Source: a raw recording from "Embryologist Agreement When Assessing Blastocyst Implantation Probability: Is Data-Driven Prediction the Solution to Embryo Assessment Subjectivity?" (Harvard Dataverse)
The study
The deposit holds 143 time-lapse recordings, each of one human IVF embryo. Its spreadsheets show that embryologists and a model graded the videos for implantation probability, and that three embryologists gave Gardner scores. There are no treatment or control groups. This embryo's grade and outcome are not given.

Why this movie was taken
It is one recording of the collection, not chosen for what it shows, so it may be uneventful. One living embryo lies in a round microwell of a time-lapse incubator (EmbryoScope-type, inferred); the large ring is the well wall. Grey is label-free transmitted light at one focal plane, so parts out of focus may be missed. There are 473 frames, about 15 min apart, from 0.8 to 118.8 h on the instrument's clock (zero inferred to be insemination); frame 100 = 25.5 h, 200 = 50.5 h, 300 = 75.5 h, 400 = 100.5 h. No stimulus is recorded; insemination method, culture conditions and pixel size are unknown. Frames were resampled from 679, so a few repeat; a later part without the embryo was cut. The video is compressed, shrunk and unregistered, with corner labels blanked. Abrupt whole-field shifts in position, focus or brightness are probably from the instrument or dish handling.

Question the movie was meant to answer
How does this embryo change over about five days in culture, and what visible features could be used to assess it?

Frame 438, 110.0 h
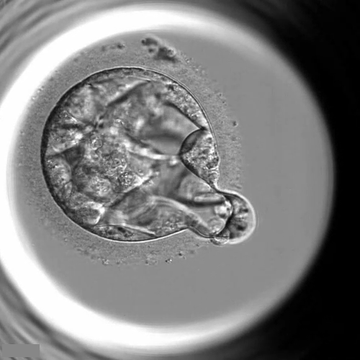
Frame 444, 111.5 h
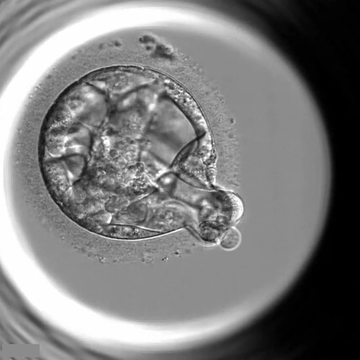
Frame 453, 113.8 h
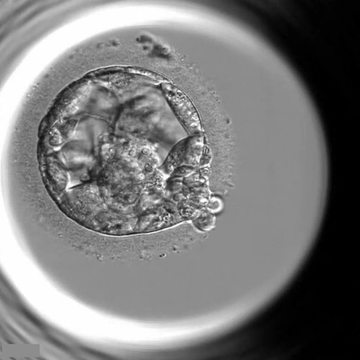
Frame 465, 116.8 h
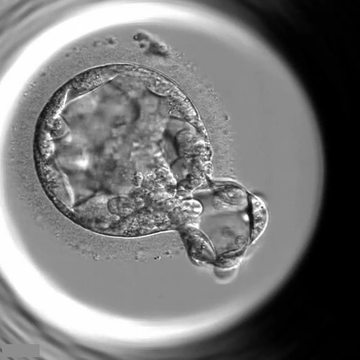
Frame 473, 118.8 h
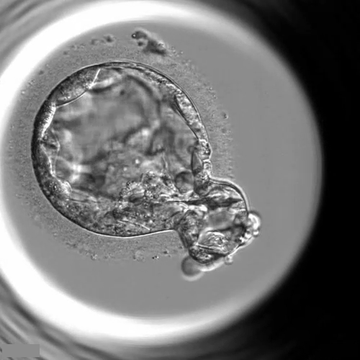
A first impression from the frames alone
Collapse intervals lengthen at each cycle, roughly doubling, while the outgrowth peaks larger. The notes time the collapses at 110.8, 111.8, 113.8 and 117.5 h, so the gaps are about 1.0, 2.0 and 3.7 h (each ±0.25 h). The last vesicle was also about twice the area of the earlier peaks. A random leak need not give this ordering. Inference: the burst threshold rises each cycle, through junction reinforcement, more cells plugging or lining the neck, or a larger merged reservoir that takes longer to reach breaking pressure. Three intervals in one embryo, the first collapse being only local, could still be chance.

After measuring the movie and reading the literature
Embryo bud empties four times, pauses lengthening
In one human blastocyst pushing through a slit in its shell, an outside bud filled and emptied four times at gaps of 1, 2 and 3.75 hours, but bud size did not rise at every cycle, the shortest gap followed an incomplete emptying, and only the last full cycle stands out.

The claim needs a second zona-opened embryo and a measure of burst pressure or junctions. Neither was available: 0 of 3 other movies has a bud outside the zona. What follows describes 1 embryo and 4 collapses.

By about 71.5 h two straight lines cross the zona, probably a laser channel, though no procedure is recorded. From 108 h the blastocyst herniates there, and its outside bud fills and empties. The timing in the first note is right: abrupt losses at 110.75, 111.75, 113.75 and 117.5 h and no others, giving gaps of 1.0, 2.0 and 3.75 h. Sampling leaves the ratios at 1.42-2.98 and 1.56-2.27.

Bud size does not follow the same order. Before each collapse it is 3934, 3108, 4201 and 6894 px: up in 2 of 3 steps, with only the last clearly larger. Three thresholds agree.

Nor do the cycles start alike. The first collapse left 1874 px in the bud, the next two 862 and 1415, so the shortest gap began half full. From a matched 1900 px the waits are 1.72, 0.95, 1.27 and 3.16 h. The full series is not monotonic, but the last three still rise, so partial emptying cannot be everything.

The longer waits are not slow filling. Growing from 1900 to 3100 px took 0.86, 0.70, 0.59 and 0.42 h, although growth in the first hour after collapse did weaken. In the last full cycle the bud passed its previous burst size in 1.25 h, then held near 7000 px for about an hour.

A rising burst pressure predicts more zona stretch. The radius before collapse is 90.0, 89.8, 89.9 and 88.5 px, which does not support it; the proxy is rough and would fail if the neck sealed the bud. By eye the bud wall goes from one or two large cells to several around a wide cavity. Greater capacity from more cells is my inference, not a count.

Chance is open: random gaps rise in order one time in six and rise this steeply 6% of the time, though much less often if rupture is regular.

Resampling to 15 min limits precision and could hide a very brief event; a single focal plane could bias bud area. One repeated frame (466) does not alter the order.

Nearest known is mouse hatching, where the outside portion repeatedly collapses (PMC5383253); multiple human collapses are also described (PMC11247853). Only the per-cycle values are new. The record does not mention them; the source paper was not found.

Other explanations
1. Chance ordering of irregular ruptures, about 20%. For: three exchangeable gaps rise in order with probability 0.167; for fully random (exponential) gaps, both steps of at least 1.8x occur with probability 0.06, the criterion being chosen after seeing the data. Against: for more clock-like gaps (CV 0.6 or 0.3) it is 0.013 or 0.0003, so chance needs very irregular rupture.
2. Burst threshold rises at each cycle through junction reinforcement (the first reader), about 12%. For: last bud larger and held about 1 h; matched-fill waits rise over the last three cycles. Against: second peak smaller than first; zona radius at collapse flat or lower. This is a rough proxy for pressure and fails if the neck isolates the bud or the zona yields.
3. Neck plugging by cells, about 10%. For: granular cells fill the neck from 458, pinched at 467. Against: zona radius fell 88.5 to 86.3 px with collapse four, so sealing was incomplete. Could affect only the last full cycle.
4. Missed collapses, focus or resampling artefact, about 3%. Frames are 15 min apart, resampled from a denser source; an event recovering within 15 min could be missed. No other drop over 4% was found.

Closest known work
Nearest, opened in passages: PMC5383253, mouse '8-shaped' hatching. The portion outside the zona collapses and re-expands in nearly 85% of embryos, median 2 (IQR 1-4) outside collapses. Same: repeated collapse of an outside bud. Differs: mouse; no interval or peak size by cycle in the passages read.
PMC11247853 (opened in passages): human blastocysts with multiple collapses, time and recovery recorded, linked to aneuploidy. Differs: no interval against cycle number or herniated bud in the passages read.
PMC6334947 (opened in passages): thawed human blastocysts, 2.0 +/- 1.5 contractions; fewer trophectoderm cells per area goes with more contractions. Compatible with more wall cells, fewer collapses. Differs: between embryos, not between cycles.
PMC10546075 (opened in passages): meta-analysis of human collapse; cites Esbert 2017 on assisted hatching and collapse (not opened).
PMC8664257 (not opened; abstract): Hydra inflation-deflation cycles, analogy only.
Left as new: only the per-cycle timing and bud sizes in one human embryo.

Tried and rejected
Missed collapses: none found. Compact-stage shrinkage at 411-413 as the true first of the series: mild, little cavity, under the 4% criterion because debris fills the outline; counting it would put a gap of over 7 h before the 1 h gap and break the trend, but it is a different stage and was left out. Slower refilling as the cause: rejected over a matched range (0.86, 0.70, 0.59, 0.42 h), although slopes just after collapse do fall. Rising zona stretch: not seen. Incomplete first emptying as the sole cause: rejected, since matched-fill waits for the last three cycles still rise. First segmentation took in a neck wedge and debris; repeated without those sectors at three thresholds, same order of peaks. Counting bud wall cells: tried on enlargements, too blurred and single-plane for a number. Correction: my earlier by-eye matched-fill times (1.5, 0.75, 1.0, 2.9 h) are replaced by the computed 1.72, 0.95, 1.27, 3.16 h.

